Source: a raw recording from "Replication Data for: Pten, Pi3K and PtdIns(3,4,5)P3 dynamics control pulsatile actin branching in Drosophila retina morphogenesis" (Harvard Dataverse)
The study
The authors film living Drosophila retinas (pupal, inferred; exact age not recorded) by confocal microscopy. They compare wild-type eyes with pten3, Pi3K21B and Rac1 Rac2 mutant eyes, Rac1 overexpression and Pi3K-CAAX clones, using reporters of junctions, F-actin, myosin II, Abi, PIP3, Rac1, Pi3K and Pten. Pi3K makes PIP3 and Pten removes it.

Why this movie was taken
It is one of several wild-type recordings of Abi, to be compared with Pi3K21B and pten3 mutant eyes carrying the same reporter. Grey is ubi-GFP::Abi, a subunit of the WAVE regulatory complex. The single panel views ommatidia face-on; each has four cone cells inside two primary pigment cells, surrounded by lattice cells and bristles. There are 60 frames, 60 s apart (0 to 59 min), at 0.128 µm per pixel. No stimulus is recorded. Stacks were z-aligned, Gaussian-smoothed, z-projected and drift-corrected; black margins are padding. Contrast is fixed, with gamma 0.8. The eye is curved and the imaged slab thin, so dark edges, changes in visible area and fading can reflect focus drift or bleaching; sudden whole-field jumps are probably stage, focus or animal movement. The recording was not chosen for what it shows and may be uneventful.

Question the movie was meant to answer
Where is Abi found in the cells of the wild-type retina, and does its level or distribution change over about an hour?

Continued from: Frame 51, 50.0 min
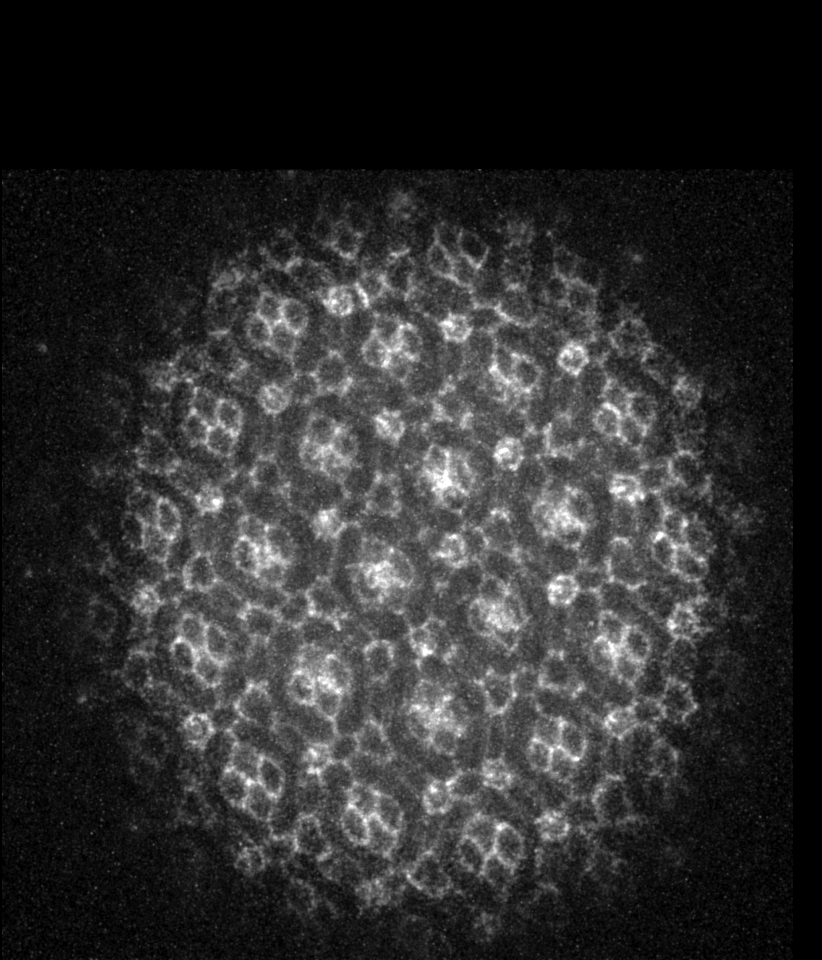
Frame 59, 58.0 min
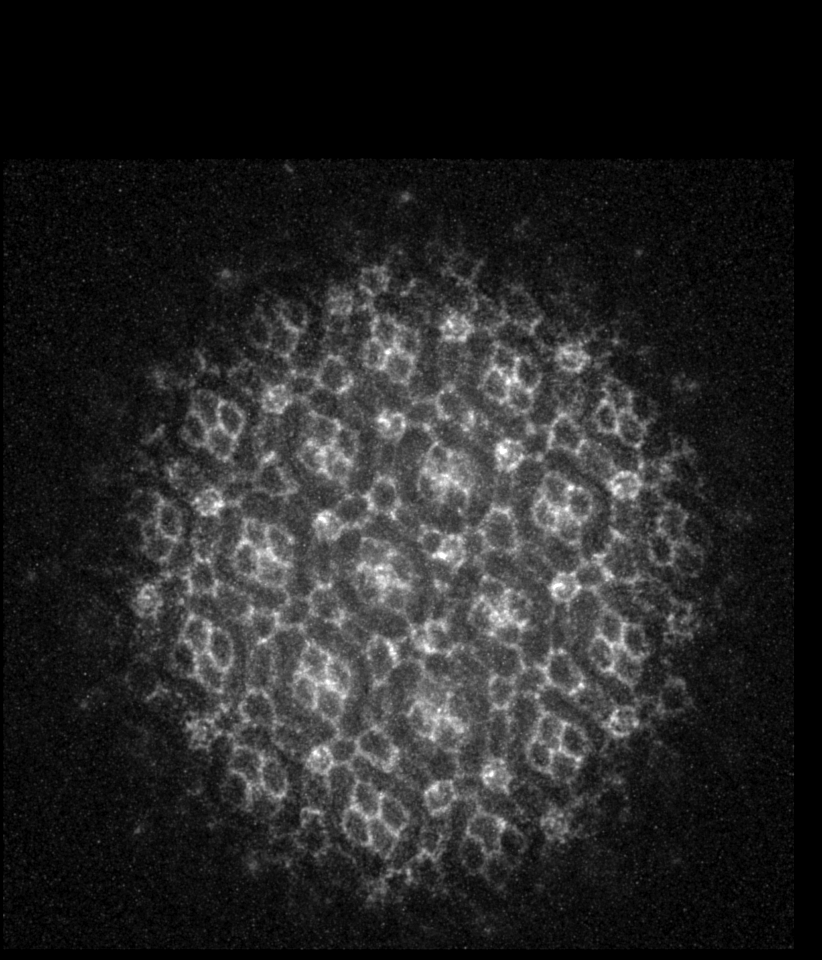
The cone cells now show their apical Abi borders across most of the eye, as the sampled level keeps moving apically over the dome. Cone groups fade around the top, right and lower-left rims. Further in, the group right of centre resolves from mesh into four outlined cells, mostly by 55 minutes, and those in the upper right, left and lower left follow by 57 to 58. Only the most central groups keep the deeper mesh, now somewhat dimmer. Loss on several sides fits a slab shift better than tilt or coordinated WAVE relocation.

Lattice cells gain closed Abi rings in the same period, including one right of centre from about 54 minutes and another toward the upper right by 57. Across the lattice, borders stand out about 4% more from their surroundings at 58 than at 54 minutes. A gain shared by many cells points to depth, so their borders are probably apical too, and ring-building alone is weak evidence of WAVE recruitment. Changes that reverse in one cell while its neighbours hold remain the better candidates for turnover.

Primary pigment cells stay Abi-poor and bristle groups inside the rim Abi-rich, so nearly an hour passes without a convincing change in wild-type distribution.

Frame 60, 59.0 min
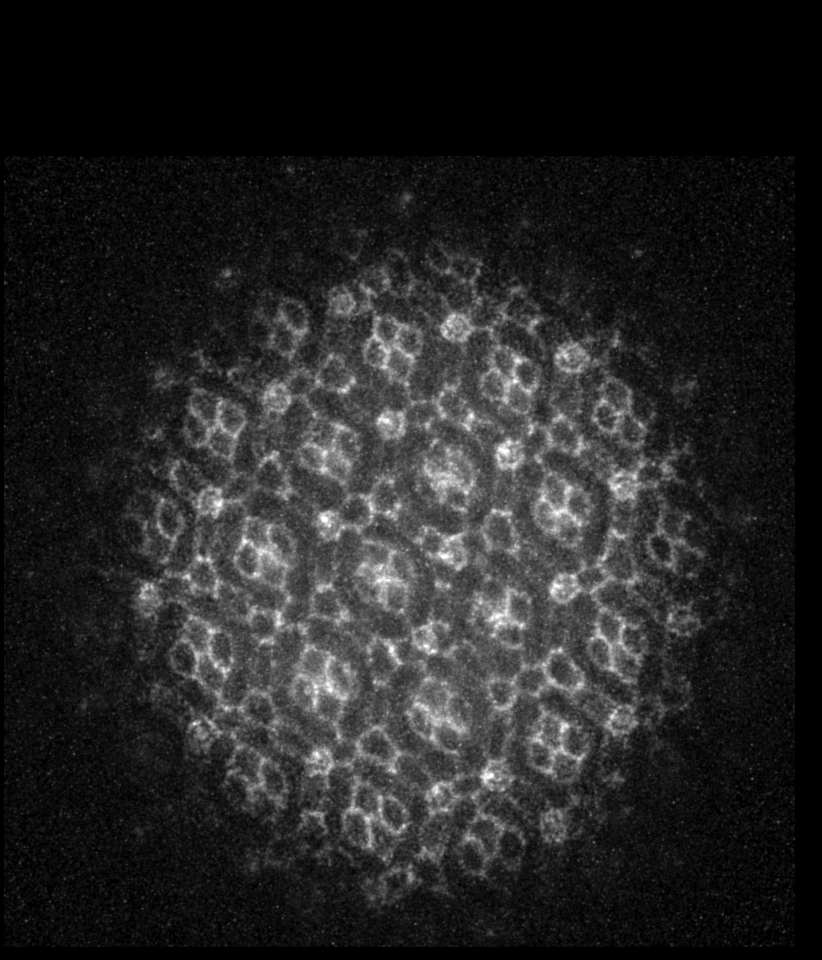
The innermost cone cells, the last to keep the patchy Abi mesh, show more of their Abi-lined borders, though intermittently. The lower-central group resolves its lower pair within this minute, and the group to its right shows two outlined cells, clearer than before. In the central group a cross of bright contacts where its four cells meet stands out again: it was visible at 56 to 57 minutes and less distinct at 58. Borders and mesh appearing by turns in the same cells supports two neighbouring levels, with the slab near the boundary between them.

The edge of the visible eye hardly moves in this step, so a further apical shift is not needed. Cone cells at the right rim dim while some outlines at the top and bottom rims become clearer, which may mean a slight tilt. Rapid Abi recruitment to central contacts is possible, but such minute-to-minute alternation cannot separate it from small depth changes.

Primary pigment cells remain Abi-poor and bristle groups Abi-rich. Over the hour, wild-type Abi thus keeps its cell-type distribution, with local lattice turnover suggested but unproven, and changes in sampled depth preclude a firm reading of small level changes.

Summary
The wild-type retina keeps its cells in a fixed pattern. Abi, as part of the WAVE complex, lies largely where branched actin growth could push on cell borders. At 0 min Abi is high in cone cells and bristle groups, outlines many lattice cells, and is weak in primary pigment cells, where the signal is about half that of central cone groups. That ranking holds to 59 min, and no ommatidium visibly rearranges. Cone cells show two Abi arrangements: crisp four-cell outlines and a patchy mesh, probably beneath them. Outlines replace mesh abruptly at 12 and 26 min, when nearly all cone groups dim together by 7 to 8%, and from rim to centre at 34 to 42 and 50 to 59 min, as rim ommatidia fade. At 49 min the eye jumps again, but the rim partly recovers, cone groups brighten by about 5% and the mesh persists. The bright, meshed zone moves about 25 µm across the tissue with the visible disc, so it marks a depth, not particular ommatidia. This fits a slab drifting mostly apically over the domed eye, with tilt, rather than coordinated Abi relocation. On top of this, lattice cells gain and lose border Abi individually over a few minutes. Local WAVE turnover is a likely but unproven explanation.

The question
The movie answers it partly. Where Abi is found is clear: at cone-cell borders and in a cone-cell mesh, in bristle groups, and along lattice borders, with only weak diffuse signal in primary pigment cells. The frames at 0, 26 and 59 min show this same ranking. Whether its level changes is not settled. Meshed cone groups at and below the centre rise about 14% from 12 to 25 min, then fall to slightly under their starting level by 59, following the tilt and the later apical shift. Those below the centre are still slightly brighter at 59 than at 0 min, which argues against bleaching as the main cause of fading. No coordinated redistribution is convincing. Comparing mutants would need depth-matched ommatidia.

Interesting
1. Cone cells may hold a second Abi pool beneath their apical borders, perhaps supporting a deeper actin network. I am fairly confident that two levels exist, but not of what the mesh is. In other work, the junctions around the cone cells come to stand higher than those bordering the lattice (PMC12848579), so cone and lattice borders need not come into view at the same depth. Full-depth stacks with E-cadherin, F-actin and membrane markers would place the mesh.

2. Border Abi in 79 central lattice cells varies by about 5%, with excursions that persist for 2 to 3 min and are essentially uncorrelated between cells that share no border. Depth steps instead affect nearly all cone groups together, so each lattice cell or contact may cycle WAVE on its own. One upper-right cell, for example, has a bright ring at 12 to 16 min, a faint one at 20 to 22 and a closed one again by 23 to 25. Confidence is moderate, because single cells could also move slightly in and out of the slab. Earlier work reports oscillating contraction and growth at lattice contacts (PMC12848579). Co-imaging Abi with a junction marker, tracking depth and correlating Abi with contact length would test this; PIP3 and Rac1 reporters could show what comes first.

3. Primary pigment cells stay Abi-poor although the ubiquitin promoter is expected to be broadly active. They may retain less WAVE complex, or simply have less membrane in the slab. In other work their dense apical actin ribs depend on the formins Dia and DAAM (PMC12848579), so they may rely less on WAVE there, which is a guess. The contrast is certain, its cause is not. Compare endogenous Abi and Scar/WAVE with a ubi-driven free-GFP and membrane control.

